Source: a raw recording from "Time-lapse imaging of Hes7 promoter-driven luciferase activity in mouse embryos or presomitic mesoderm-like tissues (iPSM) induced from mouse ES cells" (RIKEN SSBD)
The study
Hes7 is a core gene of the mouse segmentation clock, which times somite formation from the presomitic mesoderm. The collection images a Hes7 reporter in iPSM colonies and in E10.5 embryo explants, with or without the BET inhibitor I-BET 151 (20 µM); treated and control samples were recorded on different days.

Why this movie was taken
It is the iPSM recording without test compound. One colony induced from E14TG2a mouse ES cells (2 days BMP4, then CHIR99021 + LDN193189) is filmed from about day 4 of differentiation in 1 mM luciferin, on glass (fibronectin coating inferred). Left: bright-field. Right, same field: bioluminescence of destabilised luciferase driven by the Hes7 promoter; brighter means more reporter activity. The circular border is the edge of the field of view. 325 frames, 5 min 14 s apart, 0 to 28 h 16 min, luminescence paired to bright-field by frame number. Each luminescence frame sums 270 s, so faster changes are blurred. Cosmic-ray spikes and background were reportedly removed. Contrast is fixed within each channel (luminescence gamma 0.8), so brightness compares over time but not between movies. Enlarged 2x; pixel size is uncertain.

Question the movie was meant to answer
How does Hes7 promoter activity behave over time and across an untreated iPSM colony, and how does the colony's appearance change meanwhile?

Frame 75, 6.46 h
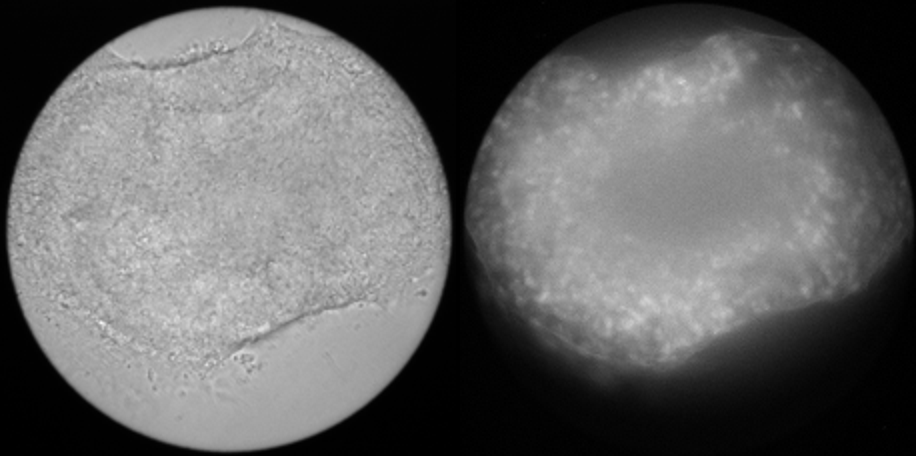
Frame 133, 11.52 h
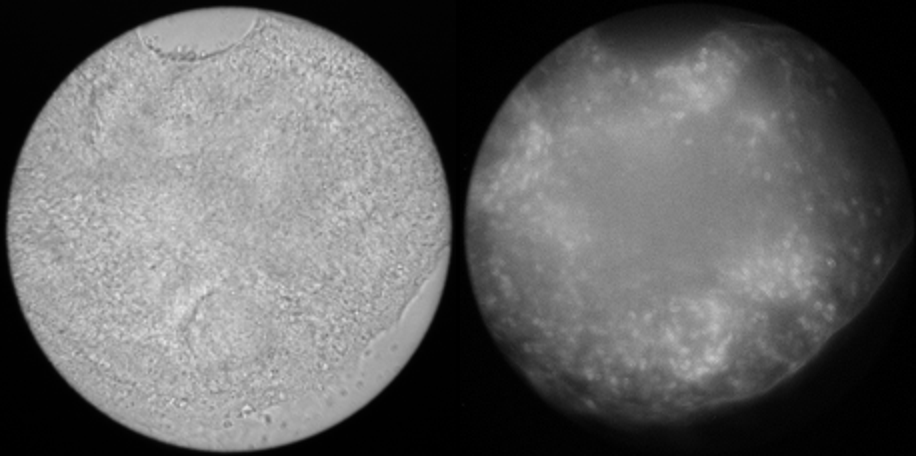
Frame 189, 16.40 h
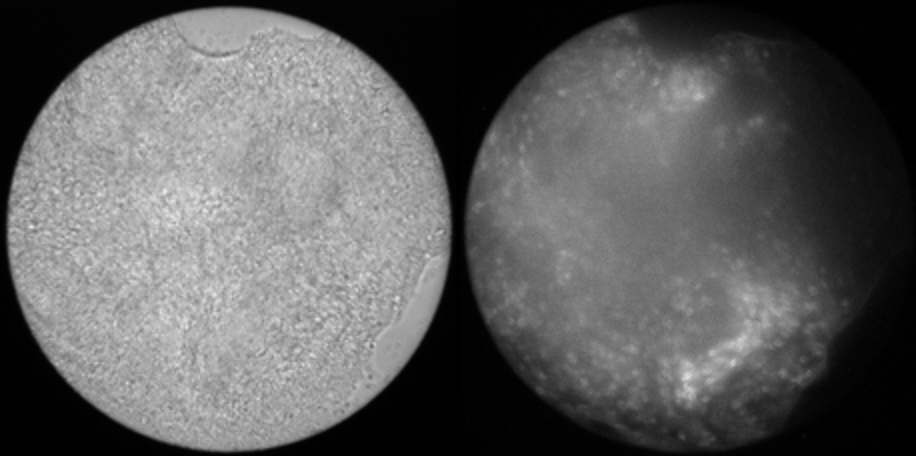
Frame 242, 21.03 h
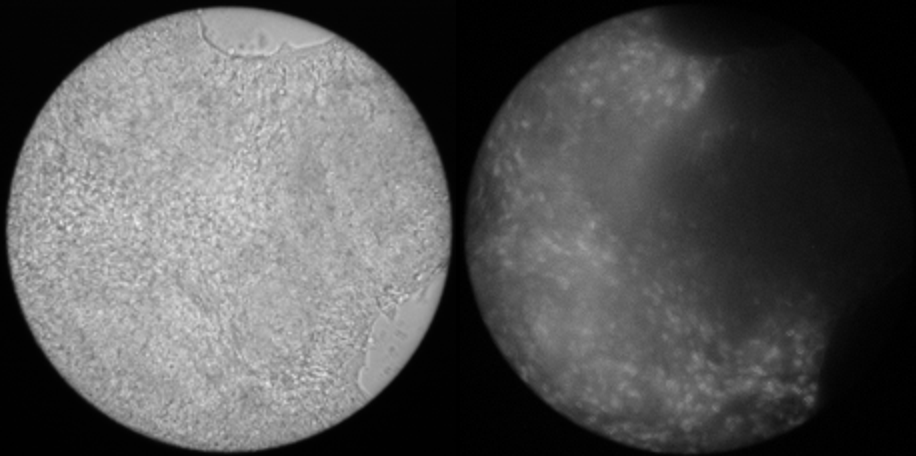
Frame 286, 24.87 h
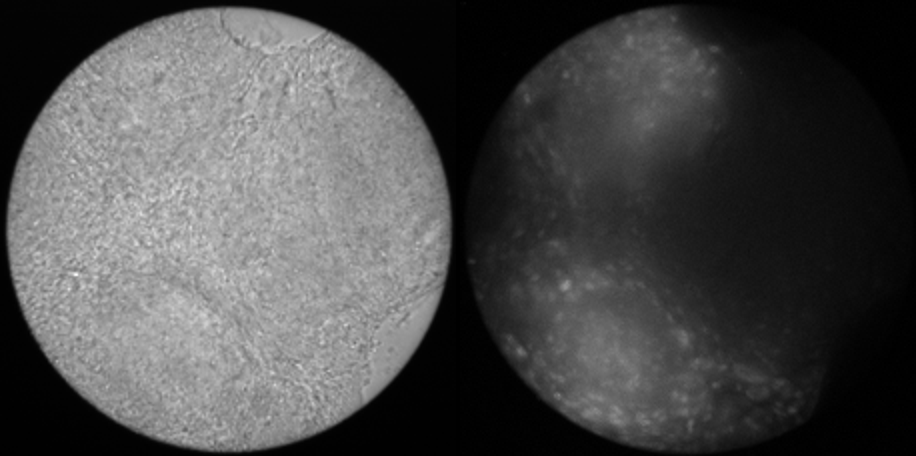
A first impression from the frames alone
A second rounded tissue mass appears inside the newly silent flank. Seen: from about 14.5 to 15.3 h bright-field shows a faint roundish patch with different texture. It is clear as a darker disc at 16.1 to 17.7 h, stretches into an oval by 18.5 h and then blends into the sheet. The notes describe rounded masses only in the lower domain. The disc forms two to three hours after this flank's last clear high (12.3 to 12.8 h), and the small surviving Hes7 cluster lies next to its edge. Known: in embryos, PSM cells stop Hes7 cycling and then condense and epithelialise into somites. Inference: this may be the best candidate for a somite-like condensation in the movie, because it forms where Hes7 has stopped, unlike the Hes7-active lower mass. Crowding, a fold or a fluid pocket would look similar.

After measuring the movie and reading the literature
Round patch drifts into the tissue's silent zone
A faint round patch in one colony is real, but it is already there hours earlier than reported, while the clock gene still pulses, and then drifts toward the side that is switching off, so it is not shown to be a somite-like clump formed after the clock stopped.

No marker, optical section or replicate colony exists, so what the patch is made of is untested. What follows is one patch in one movie.

The untreated colony carries a faint round patch in its right half at about 14.5-18 h, as the first reader saw. It is a bright core inside a darker rim about 100 displayed pixels across. It is not unique: of 18 bright-core mottles followed from 11.5 to 17 h, three persisted strongly, this one included. Focus and illumination do not jump, and single unaveraged frames show it, so neither explains it. Enlargement and fixed contrast cannot give it a position that drifts.

What fails is the timing. The patch is present in 38 of 38 frames from about 11 to 14.3 h, nearer the colony centre. There the tissue is bright and cycling: followed with the core, luminescence peaks at 6.6, 9.2, 11.7 and 14.3 h and only then falls, to 20.3 at 16.1 h and 4.6 at 18.5 h. The first reader's own refutation test, presence before silencing, is met.

One measurement favours the reader. At fixed points where the patch lies at 16.3 h, the last high is at about 12.1 h in 11 of 21 sites. If in-focus cells stay put, the place had indeed been declining for four hours; but the patch came to it rather than forming there.

The patch and the silencing front travel in opposite directions. The half-level luminescence edge retreats left from x about 366 at 12.2 h to 292 at 16.6 h, while the patch moves right. In 5 of 5 intervals it moves right faster than in-focus texture at its core, a gap that survives removal of static pattern and longer lags, with a positive control. I infer a bulge, fold or thickness pattern in a multilayered sheet, seen by lensing. Texture decorrelates within about five frames, and some streaks after 15 h do slant rightward, so sliding past the cells is probable, not proven.

Contrast is highest just as local Hes7 falls, so a mass that begins to round during cycling and later starts to epithelialise is not excluded.

The source paper (PMC5869006, opened) reports segment borders at the periphery after each Hes7 pulse, somitic genes outside the Hes7 domain, and cells leaving focus; its figures could not be viewed. Beyond it, only the description of this drifting patch is left. The other movie, drug-treated, shows no equivalent. As a post-Hes7 somite candidate, the finding should be dropped.

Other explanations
1. Somite-like condensation formed because Hes7 had stopped (first reader): about 8%. For: local Hes7 falls as the patch becomes clearest; about half the fixed sites there had their last high near 12.1 h; the source paper reports segments in such periphery. Against: same patch present from about 11 h, through the 11.7 and 14.3 h highs in the core's frame; passes in-focus texture; no sharp border; dissolves in 2-3 h.
2. Mass begun in cycling tissue that later starts to epithelialise: about 12%. For: contrast rises from about 11 to 14-15 between 14 and 16 h. Against: no cell arrangement resolved, no lasting boundary.
3. Chance linking of unrelated mottles over 11-17 h: about 7%. For: mottles of equal strength exist, and 2 of the other 17 seeds persist as long. Against: continuous kymograph band, and no frame below 8.7 from 11 to 14.3 h.
4. Focus or illumination artefact: about 3%. Against: smooth global texture and brightness, local moving feature.
A fluid pocket cannot be separated from a bulge and is included in the main explanation.

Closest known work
Nearest, opened: PMC5869006 (the source). Same: iPSM colonies on fibronectin, Hes7 waves, peripheral segments after pulses, somitic genes outside the Hes7 domain. Left as new: only the description of one round relief patch that predates silencing and crosses the front.
PMC12516320 (opened): iPSM on fibronectin and in Matrigel; somite-like structures in 10% Matrigel, Hes7-repressed Cdh2. Differs: other reporter and medium; no such patch in passages read.
PMC8906808 (abstract only): human somitoids; says somites had not been seen in monolayer cultures.
PMC4752819 (abstract only): randomised PSM cells self-organise into emergent PSM.
PMC9919497 (abstract only): epithelialisation begins in PSM well before somite separation in amniotes, which keeps rival 2 possible.

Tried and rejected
Focus or illumination jump: rejected. Duplicated frames: none. Averaging: 7-frame means (about 37 min) cannot create an onset 3 h early, and single frames agree. Static camera pattern faking slow texture: rejected (static sd 1.1 against 5.2 in a frame; lagged test). First texture tracker failed in software; 54-frame tracks followed texture, not the patch. Local-maximum tracking jumped to another mottle before about 9.5 h and to the colony edge after about 19.5 h; neither part is used. The core-ring score alone does not single out the patch. My first statement that the 12.1 h last high belongs only to tissue the patch had not reached was too strong and is withdrawn.

